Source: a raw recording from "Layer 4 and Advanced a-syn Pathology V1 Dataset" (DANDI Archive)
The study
The authors injected alpha-synuclein preformed fibrils, which seed Lewy-like aggregates, into mouse primary visual cortex (V1) and imaged neuronal calcium there in living mice, in layer 4 at 3-6 months and at an advanced stage at 11-13 months.

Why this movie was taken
It is one of many runs collected to follow neuronal activity, and was not chosen for what it shows. Live Thy1-jRGECO1a mouse, V1, 13 months after injection; the file does not say whether it received fibrils or was a control. Two-photon imaging of jRGECO1a, a red calcium indicator in excitatory neurons that brightens when they fire; it does not label aggregates. The run is labelled DG, read as drifting gratings; stimulus times are not stored. Left: fluorescence, fixed contrast. Right: same field, rise above each pixel's 30th percentile in this clip, 0% (black) to +18% (white); fine speckle is noise, embossed edges are tissue motion. Excerpt of 59.6 s, 150 frames, 0.4 s apart (raw 10 Hz, 4 averaged), rigidly aligned and smoothed in time and space, so brief events are blurred. Bleaching not corrected. Scale not recorded; the picture may be rotated or mirrored.

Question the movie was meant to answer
Does calcium fluorescence change in this field during the visual stimulation run, and if so where, when, and in single spots or across the field?

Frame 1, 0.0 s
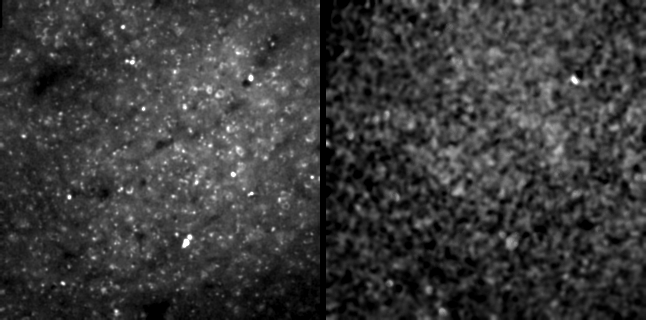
Excitatory neurons of the mouse's primary visual cortex fill this field, their cell bodies embedded in neuropil, the felt of dendrites and axons through which they exchange signals. When a neuron fires, calcium enters through voltage-gated channels, binds jRGECO1a and brightens it. Once firing stops and pumps clear the calcium the signal falls quickly: V1 cells of Thy1-jRGECO1a lines had half-decay times of 0.11-0.18 s after a grating response [PMC6181368]. Many V1 neurons prefer particular grating orientations or directions, so drifting gratings should recruit scattered subsets of cells, while shared input or arousal can lift the whole neuropil. The run can show whether such activity occurs, but not whether this mouse carries aggregates.

Some somata appear as rings, because the indicator carries a nuclear export signal, and the dark gaps and streaks are probably blood vessels. The many compact bright spots are not necessarily active cells: jRGECO1a accumulates in lysosomes as bright, poorly responsive puncta [PMC4846379], and aged neurons gather autofluorescent lipofuscin.

At the start, the neuropil in the upper-central part of the field sits slightly above its baseline, with no cell body clearly firing. This may be weak population activity, though unbleached indicator early in the clip could contribute. The one intense spot is paired with a dark edge beside a very bright object, which fits tissue displacement better than a calcium transient.

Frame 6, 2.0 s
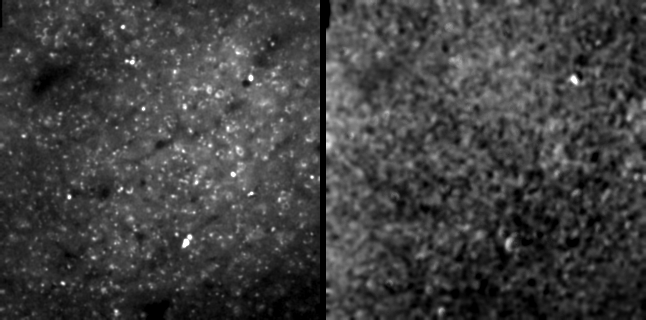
The neuropil on one side of the field, around and beyond the large vessel-like gap, brightens as a broad sheet rather than cell by cell. It climbs from about 0.8 s, from roughly 1.5% above baseline to 8% by 2.0 s, is strongest at that edge and grades off inward, while the neuropil through the middle and opposite side changes by about 1% or less. Bleaching cannot produce the rise. Its pace suits many weakly active axons and dendrites summing their calcium, perhaps through shared visual input or arousal. The gap rises only about a third as much as its surroundings, as expected if the light comes from neuropil rather than from stray light spread over the whole field.

Tissue movement is a weaker alternative. The blank alignment margin shows that the field shifted near the onset, but once aligned the compact objects along that side hardly move and keep their pattern as the neuropil brightens. Bright objects and dim tissue rise by similar absolute amounts, so this is a diffuse signal added between the puncta. A subtle depth change is not excluded. No soma shows a clear, separate transient, and without stimulus times the rise cannot be tied to a grating.

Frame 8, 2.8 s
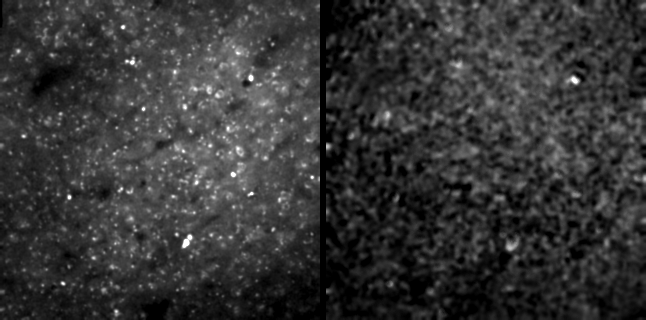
The broad rise at one side of the neuropil collapses: the sheet beside the vessel-like gap dims by 2.4 s and by 2.8 s has fallen to about 3% above baseline, while the central and upper neuropil stays faintly raised. If the rise was calcium, the many axons and dendrites stopped firing together and their pumps cleared it, a fall of under a second that jRGECO1a can follow.

The crescent by the brightest pair has swung to its lower edge, so the tissue did move slightly sideways. Yet the pattern of compact objects beneath the sheet stays the same as at its peak, and so small a sideways shift would not empty a broad, smooth sheet. Calcium is therefore somewhat the better reading, with a subtle depth change still possible.

As the sheet fades, a few small spots below the gap, and another in the upper part of the field, persist or grow slightly. They could be individual somata or processes holding calcium longer than their surroundings, but they are weak and lie among bright puncta that displacement could highlight, so no cell can yet be called active.

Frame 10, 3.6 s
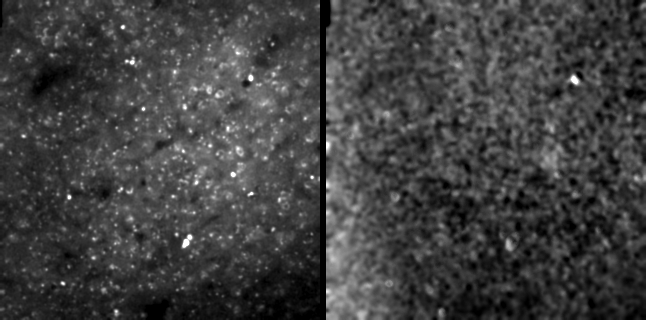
The neuropil on the side of the large vessel-like gap brightens again as a sheet, only about a second after the last one collapsed. It is already rising at 3.2 s and is clearly stronger at 3.6 s, about 9% along the edge and 12% in the corner below the gap, grading off toward the middle, where the lower-central tissue stays dim. Many axons and dendrites firing together a second time could do this, and repeated visual or arousal input would suit it.

Two faint rings in the sheet's region sit around compact bright objects rather than around newly lit somata. Slight blurring of those objects could make them, but so could unresponsive puncta that stay constant while the neuropil around them brightens, which lowers their fractional rise. Compact objects there hardly move and keep their pattern, so tissue motion gains little support, although the crescent on the brightest pair changes again. The small spots below the gap, which I considered possible lingering somatic calcium, fade into the background, weakening that reading. A soft patch right of centre brightens slightly, but no soma shows a distinct transient.

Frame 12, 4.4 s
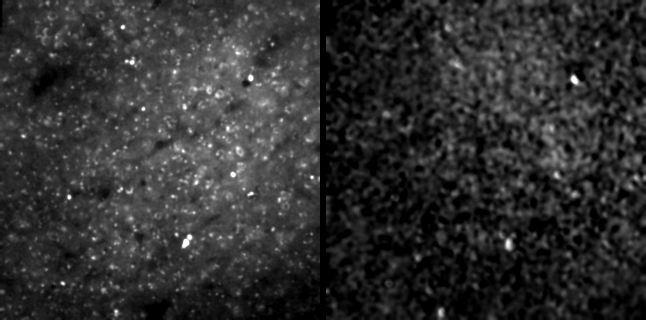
The neuropil beside the vessel-like gap loses its second broad rise, partly by 4.0 s and almost wholly by 4.4 s, when the tissue on that side is back at the level it held before the first sheet. If calcium made the signal, many axons and dendrites went quiet together and pumps cleared it in under a second. The two peaks, at about 2.0 and 3.6 s, are spaced similarly to the intervening trough and this one. Two cycles could reflect rhythmic visual drive, but also body movement, and they are too few to establish a rhythm.

The neuropil right of centre and above it does not follow this collapse: a soft patch stays modestly raised throughout, so it is a better candidate for local population activity, though uneven movement could still explain it. A short streak in the upper field becomes clearer and may be a process or a shifted edge. The rings around compact objects fade but remain, and no soma shows a convincing transient.

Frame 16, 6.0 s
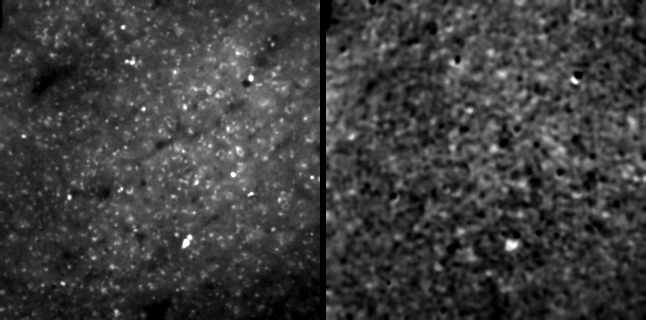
The tissue shifts first, and only then does the neuropil brighten. The field stays quiet through 4.8 s, then by 5.2 s many compact bright objects gain a dark edge on one side and a bright edge on the opposite side, largely in a shared direction, which scattered firing neurons would not produce. The upper-field streak becomes such a pair beside a bright doublet, so my suggestion that it might be a process now looks wrong: it is probably displacement.

The neuropil then lifts gradually, modestly at 5.6 s and across most of the field by 6.0 s, including the side near the vessel-like gap. Many axons and dendrites could be firing together, perhaps with arousal if the animal moved, but a lasting change in depth could brighten the tissue too. This rise is broader than the first two and comes later than their spacing predicts, weakening a regular rhythm. A soft patch beside the brightest pair is too weak to call an active soma.

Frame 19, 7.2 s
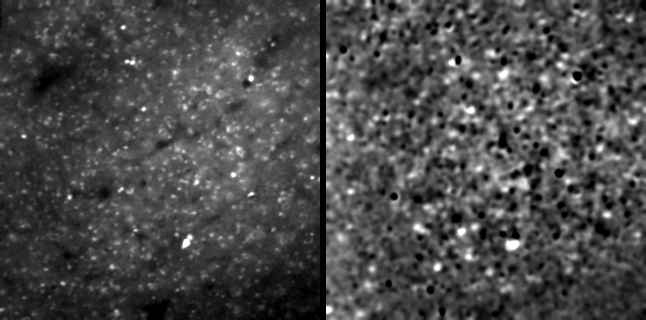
The tissue is probably sliding in depth, so that the imaging plane now cuts through slightly different cells. From 6.4 s, and strongly by 6.8 and 7.2 s, scattered compact objects fall well below baseline as round dark discs while others brighten as compact spots, intermingled across the field. Calcium entry could brighten some cells, but it would not dim so many bright objects at the same time. Several objects that were sharp at 6.0 s are visibly fainter now, as expected if they are leaving focus while neighbours enter it. At 5.2 s the paired edges pointed to sideways displacement, whereas these mostly round changes point to axial movement.

The soft patch I noted beside the brightest pair condenses into a compact spot, so it was more likely a structure coming into focus than a firing soma. The neuropil between the objects keeps climbing throughout the field and is proportionally highest on the gap side and in the corner below it, near 10% by 7.2 s against about 6% at the right. Population activity could contribute to that gradient, but the depth change now makes the 6.0 s rise weaker evidence for it.

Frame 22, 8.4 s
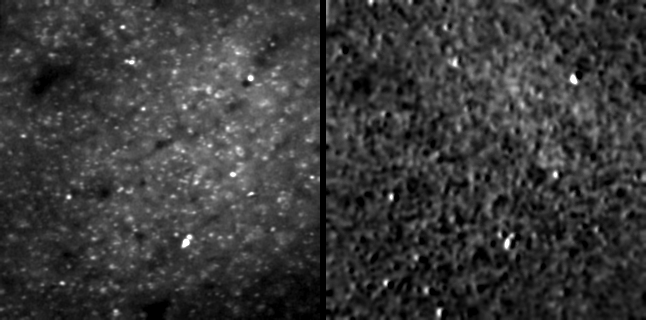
The tissue probably slides back toward its original depth, returning the earlier set of cells to the imaging plane. The dark discs and bright spots are most developed at 7.6 s, weaken together by 8.0 s, and have mostly vanished by 8.4 s. Calcium clearance could dim active cells, but it would not refill the dark discs at the same moment, so this joint reversal strengthens the axial-movement reading. The compact spot beside the brightest pair weakens too, as a structure leaving focus would. Several former discs become bright-dark pairs facing the same way, so a small sideways offset remains.

The corner below the vessel-like gap brightens to about 12% at 7.6 s, in the same place as the 3.6 s sheet and 4 s after it, so neuropil activity may be riding on the depth change. Both fall together, leaving the gap side and lower field about 3-5% above baseline at 8.4 s, and the two causes cannot be separated here. A faint rise lingers above and right of centre, near the patch that outlasted the 4.4 s collapse. Local population activity there is possible, but no soma shows a clear transient.

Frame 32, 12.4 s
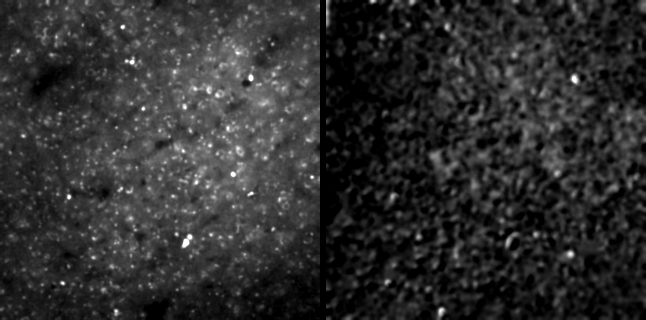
The neuropil flares briefly in one corner, on the side of the vessel-like gap but well below it, and this is the best candidate so far for local population activity. The tissue settles first, its displacement pairs weakening by 9.6 s. The corner sheet then climbs from about 5% to 12% by 10.4 s, while nearby compact objects show only faint crescents, and is back near 5% by 11.2 s. Many axons and dendrites firing together could do this, with pumps clearing their calcium in under a second, though a local tilt is not excluded.

At 12.4 s the neuropil along that whole side falls to near baseline while the centre and opposite upper side stay modestly raised. So uneven a drop is not simple bleaching; reduced activity or a renewed tilt could cause it. A soft patch near mid-field and a compact spot beyond the brightest pair brighten too. The spot may be a firing soma, but a similar one accompanied the 7.2 s depth shift, so it may be refocusing.

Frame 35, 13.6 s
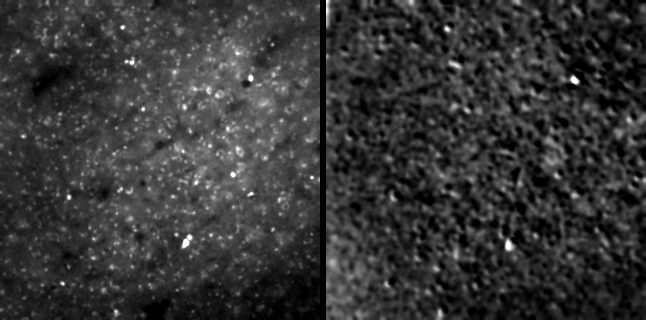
The neuropil in the corner well below the vessel-like gap brightens again, climbing from near baseline at 12.8 s to a clear sheet by 13.2 s that still holds at 13.6 s. Axons and dendrites there could be firing together, as a local population with shared input might. This time, however, the tissue moves with the rise: compact objects across the field gain matching bright and dark edges, and the brightest pair's side crescent becomes a spot at its lower edge. A repeated local tilt could therefore produce the same sheet, so I now trust the 10.4 s flare less as a sign of activity.

The spot beyond the brightest pair dims by 12.8 s and is gone by 13.2 s. Calcium clearance could do that, but the coincident shift makes refocusing at least as likely. The mid-field patch breaks into small spots and fades too. The patch right of centre outlasts the shift, remaining a weak candidate for local activity.

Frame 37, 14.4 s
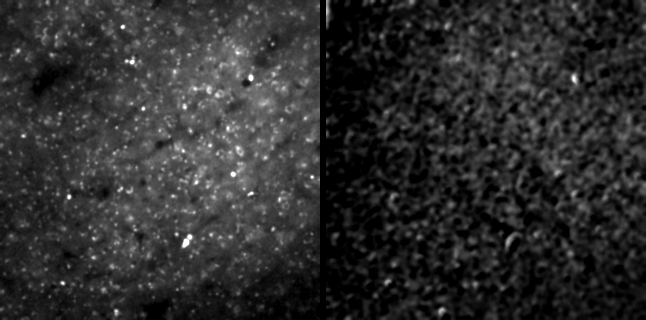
The neuropil in the corner well below the vessel-like gap loses its rise within 0.4 s, and this time the fall comes before the tissue moves back. At 14.0 s the sheet has lost more than half its height, yet the bright-dark pairs on compact objects remain nearly as they were. Sideways displacement alone therefore does not explain the sheet, so I leaned too far toward motion at 13.6 s. Axons and dendrites falling quiet together, with pumps clearing their calcium, becomes more plausible, though a local depth change is not excluded.

The tissue then largely relaxes by 14.4 s: most pairs fade and the brightest pair's lower spot becomes a side crescent. The patch right of centre dissolves with this shift, which weakens it as a site of local activity. The neuropil beside the gap drops to baseline, within 1%, while the upper-central and right tissue stays faintly raised, much as at 12.4 s. That recurring gradient could reflect tilt or uneven activity. No soma shows a distinct transient.

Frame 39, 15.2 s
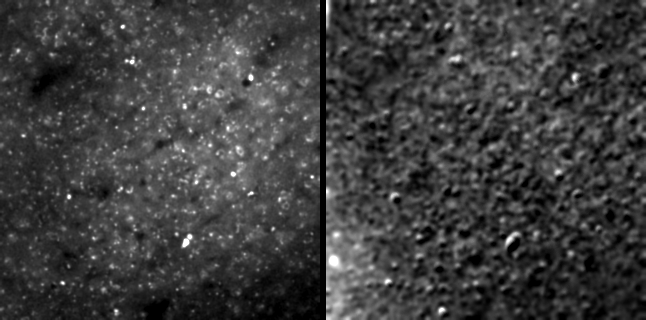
A neuron at the edge of the field, in the corner well below the vessel-like gap, may be firing along with the neuropil around it, the first good candidate for a somatic transient. A faint spot at 14.8 s grows by 15.2 s into a round, soma-sized patch with no dark partner, with a smaller spot nearby. The spot rises about 37%, twice the rise of the tissue immediately around it. The surrounding sheet climbs over the same 0.8 s from baseline to about 12%, as expected if a local group of cells and their axons and dendrites share input and take up calcium together.

Movement still competes. Bright-dark pairs sharpen across the field by 14.8 s, all facing the same way, and the neuropil beside the gap rises well above baseline. Sideways displacement would not readily make an unpaired round spot, and the other compact objects in the corner keep their pattern, so a depth shift that brings in a new cell would have to be very local. The corner also brightened at 3.6, 7.6, 10.4 and 13.6 s without so distinct a spot, at uneven intervals, and the speed of the spot's decay will help separate these readings.

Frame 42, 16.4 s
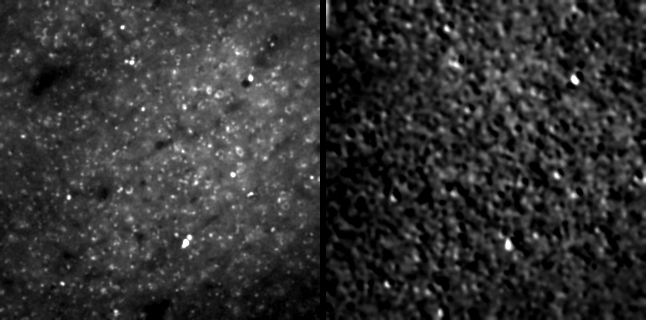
The candidate neuron in the corner well below the vessel-like gap loses its signal along with its neighbours, as cells clearing calcium after a brief burst would. Its spot is still strong but slightly smaller at 15.6 s, only a faint patch in the same place at 16.0 s, and gone by 16.4 s. The smaller nearby spot disappears by 16.0 s, and the neuropil sheet weakens at 15.6 s before falling close to baseline. In other Thy1-jRGECO1a mice the signal halves within about 0.2 s once a grating response ends [PMC6181368], so a fade of about a second fits a short run of spikes blurred by frame averaging. This remains the best somatic candidate.

The steepest drop, however, coincides with movement: by 16.0 s the bright-dark pairs turn to a new direction and the brightest pair's side crescent becomes a spot at its lower edge. The corner's other compact objects stay in focus through this sideways shift, so a cell leaving focus is the less likely reading, though not excluded.

By 16.4 s the neuropil along the gap's side is down to about 1-3% above baseline while the upper-central tissue falls less. The displacement pairs are now widespread, so whether that gradient, seen before at 12.4 and 14.4 s, reflects tilt or quieter neurons stays open.

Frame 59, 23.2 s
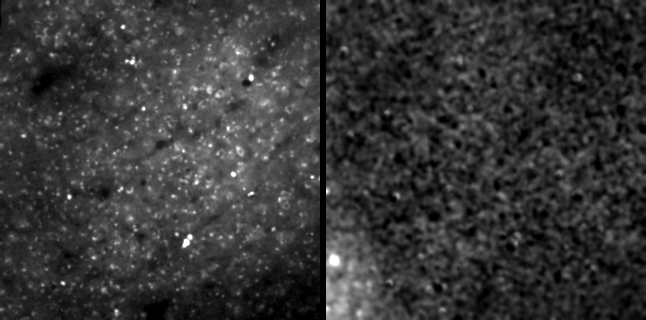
A neuron at the edge of the field, in the corner well below the vessel-like gap, probably fires again, together with the axons and dendrites around it. The corner is at baseline at 22.0 s. By 23.2 s it holds a strong, round, soma-sized spot with no dark partner, up about 38% in the same place and by the same amount as at 15.2 s, set in a graded sheet of brighter neuropil. Calcium entry driven by input shared across a local group would explain both.

This event is better evidence than the first because the tissue is less displaced: the bright-dark pairs of 16.4 to 21.6 s have mostly faded and the corner's compact objects keep their pattern. I therefore give the movement reading of the earlier fade less weight.

The gap-side sheets also begin to look timed. A modest lift at 19.6-20.0 s joins those at 3.6, 7.6, 15.2 and 23.2 s on a spacing near 4 s, as repeated visual stimuli could impose. The beat near 11.6 s is missing, and extra rises at 2.0, 10.4, 13.6 and 21.2 s fall between, the last with a brief focus change. After 21.2 s the gap side sinks to baseline by 22.0 s, more than the centre does. No other soma shows a clear transient.

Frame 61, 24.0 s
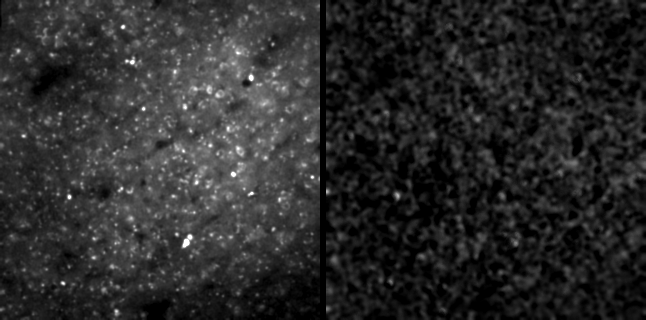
The candidate neuron in the corner well below the vessel-like gap loses its signal in stages, together with the axons and dendrites around it, as a local group would if it stopped firing and its pumps cleared the calcium. Its spot falls from about 38% to 29% by 23.6 s, when the sheet is clearly weaker. By 24.0 s only a faint patch of about 9% remains and the sheet is nearly gone.

This fall favours calcium, because the tissue is almost still. The bright-dark edges on nearby compact objects barely change between 23.2 and 23.6 s, and although a few pairs weaken by 24.0 s the displacement then is much smaller than at 16.0 s, with the corner's objects equally sharp. A cell leaving focus is hard to reconcile with that, though one cell at the very edge of the field remains limited evidence.

The neuropil across most of the field also dims by 24.0 s, with the right side staying faintly higher. With so little movement, a wider lull in activity is the simplest reading. No other soma shows a distinct transient.

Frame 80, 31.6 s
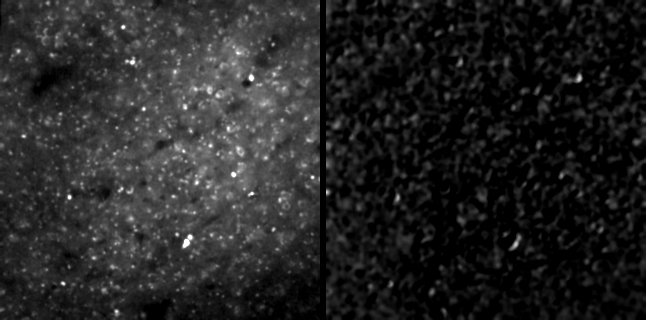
The axons and dendrites along the gap side probably take up calcium together again, though more weakly. The neuropil first sinks from its faint lift at 24.0 s to its lowest level so far by 26.0 s, while compact objects stay nearly free of paired edges; a lull in activity could do this, with slow bleaching adding to it. A sheet then climbs along the gap-side edge from just below baseline to about 5% at 26.8 s and is gone by 28.0 s. It rises while compact objects hardly move and keep their pattern, so motion explains it poorly. A smaller lift on the same side follows at 31.2 s and is fading at 31.6 s. Both fall near the 4 s spacing of the sheets at 15.2, 19.6 and 23.2 s, which strengthens the case for timed visual drive.

Much of the rest is the tissue moving: matching bright and dark edges appear throughout the field by 28.0 s, turn to a different direction and strengthen by 29.2 s, fade by 30.4 s and partly return by 31.6 s. A gap-side lift near 29.6 s comes with this shift, so it is weak evidence for activity. The candidate corner neuron shows no spot, and no other soma fires distinctly.

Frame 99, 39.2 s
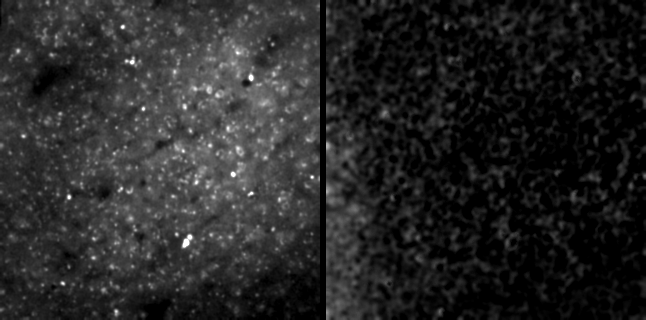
The neuropil brightens twice while the tissue is least displaced sideways, so sideways motion alone is a poor explanation. The tissue first shifts repeatedly, with the paired edges changing direction at 32.8 and 34.0 s. Those edges largely vanish by 35.2 s, when a modest lift spans most of the field and is strongest on the gap side, near 4%. They return at 36.8 s, weaken at 38.0 s, and are nearly gone by 39.2 s, when a clearer sheet has risen to about 5% within 0.8 s.

This second sheet hugs the gap-side edge from below the gap to the corner and grades off toward the middle, while the rest stays near baseline. Both sheets keep the spacing near 4 s that followed 26.8 and 31.2 s, so axons and dendrites driven by a repeating visual stimulus are a good explanation. A few compact objects show as small dark discs at 39.2 s. Slight defocus could do this, but bright, unresponsive puncta would look the same when the neuropil around them brightens, and the tissue pattern is otherwise unchanged.

The candidate corner neuron shows no spot within the 39.2 s sheet, so the neuropil there can brighten without it. No other soma shows a distinct transient.

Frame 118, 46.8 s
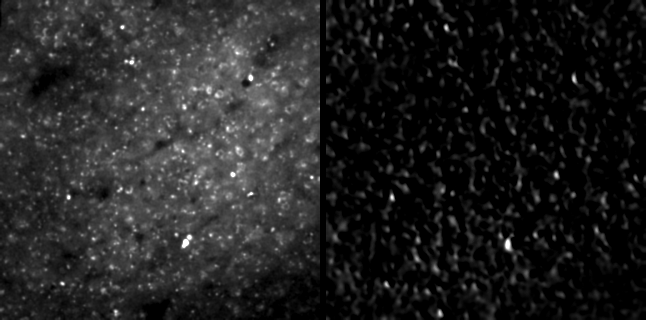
The axons and dendrites along the gap side brighten again, probably as a local group sharing visually timed input. The 39.2 s sheet is gone by 40.4 s and the field stays quiet at 41.6 s. By 43.2 s a stronger sheet runs the length of that edge, reaching about 12% in the corner below the gap and grading into a faint lift across much of the field. It comes 4 s after the last, as those at 35.2 and 39.2 s did. By 44.4 s most of the field is below baseline, a fall fast enough for calcium clearance.

The corner holds several small bright cores that may include the candidate neuron, but it stands only slightly above the sheet, so I cannot call it active. Paired edges are sparse at 43.2 s, as at 39.2 s, arguing against sideways motion. Small dark discs again accompany the sheet, but dim neuropil and bright puncta gain similar absolute amounts of light, so constant puncta within brighter neuropil account for them; a small depth change may add to it.

From 45.6 s, and more strongly at 46.8 s, elongated bright edges sharing one direction show the tissue shifting sideways. No soma shows a separate transient.

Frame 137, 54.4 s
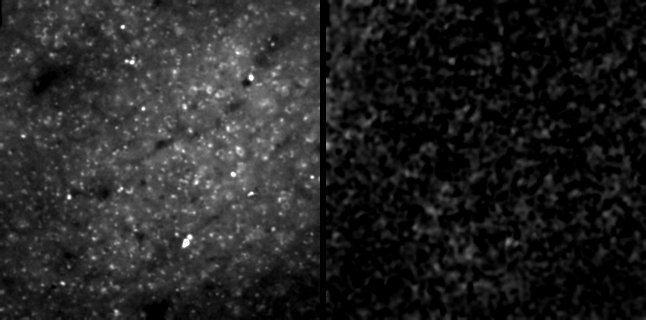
The axons and dendrites of the gap side brighten and fade while the tissue is held still in a displaced position. A sheet rises there from about 46.4 s, reaches roughly 5% in the corner by 47.6 s and is mostly gone by 48.0 s, yet the paired edges stay the same throughout. Sideways motion therefore cannot make it, and it again keeps the 4 s beat after 43.2 s. The field then dips below baseline at 48.4-48.8 s, and the gap-side edge and corner lift once more near 50.0 s, off that beat and as the tissue shifts back. Bleaching cannot reverse like this; a brief lull in firing or the shift could explain the dip.

The lower-central tissue beside the brightest pair then brightens, by about 3% at 53.2 s, and largely fades by 54.4 s. Here a depth change is the better explanation: many compact objects lose contrast or turn into dark discs from about 52 s, most strongly at 53.2 s, the largest such disturbance since 7.6 s, and recover as the lift fades. One soft patch holds its place from 52.0 to 54.4 s, but without a soma outline it is a weak candidate for local activity. The corner neuron shows no distinct spot.

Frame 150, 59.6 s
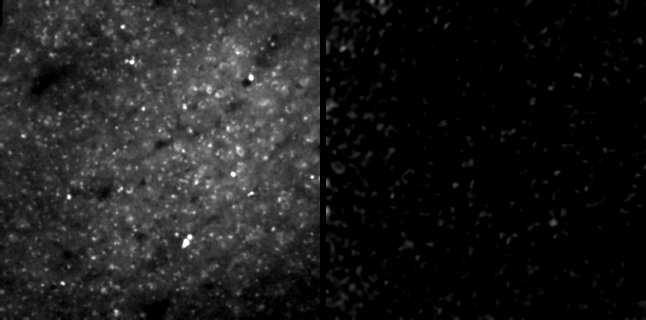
The neuropil falls into its longest lull of the clip, probably because its axons and dendrites fire less together, on top of a slow decline of about 5% since the start that bleaching could produce. The remaining lift fades first along the gap side below the gap, lingers in the lower-central tissue at 55.2 s, and is gone almost everywhere by 56.4 s. This roughly two-second decline is slower than the earlier collapses and brings few paired edges, so sideways motion explains it poorly. No sheet appears near 55.2 s, where the 4 s beat would place one. The weak lower-central patch disappears with its surroundings and gains no support as a separate active site.

The gap-side neuropil recovers faintly from 58.8 s, is highest at 59.2 s, near the next beat, and slips again by 59.6 s, while the rest stays below baseline. Bleaching cannot cause that rise. No soma fires distinctly. Across the run, fluorescence changes mainly as regional sheets, most often on the gap side and often about 4 s apart, as a repeating stimulus would drive them, with one probable firing neuron in the corner below it. Movement remains a confound, and no response can be assigned to a particular grating.

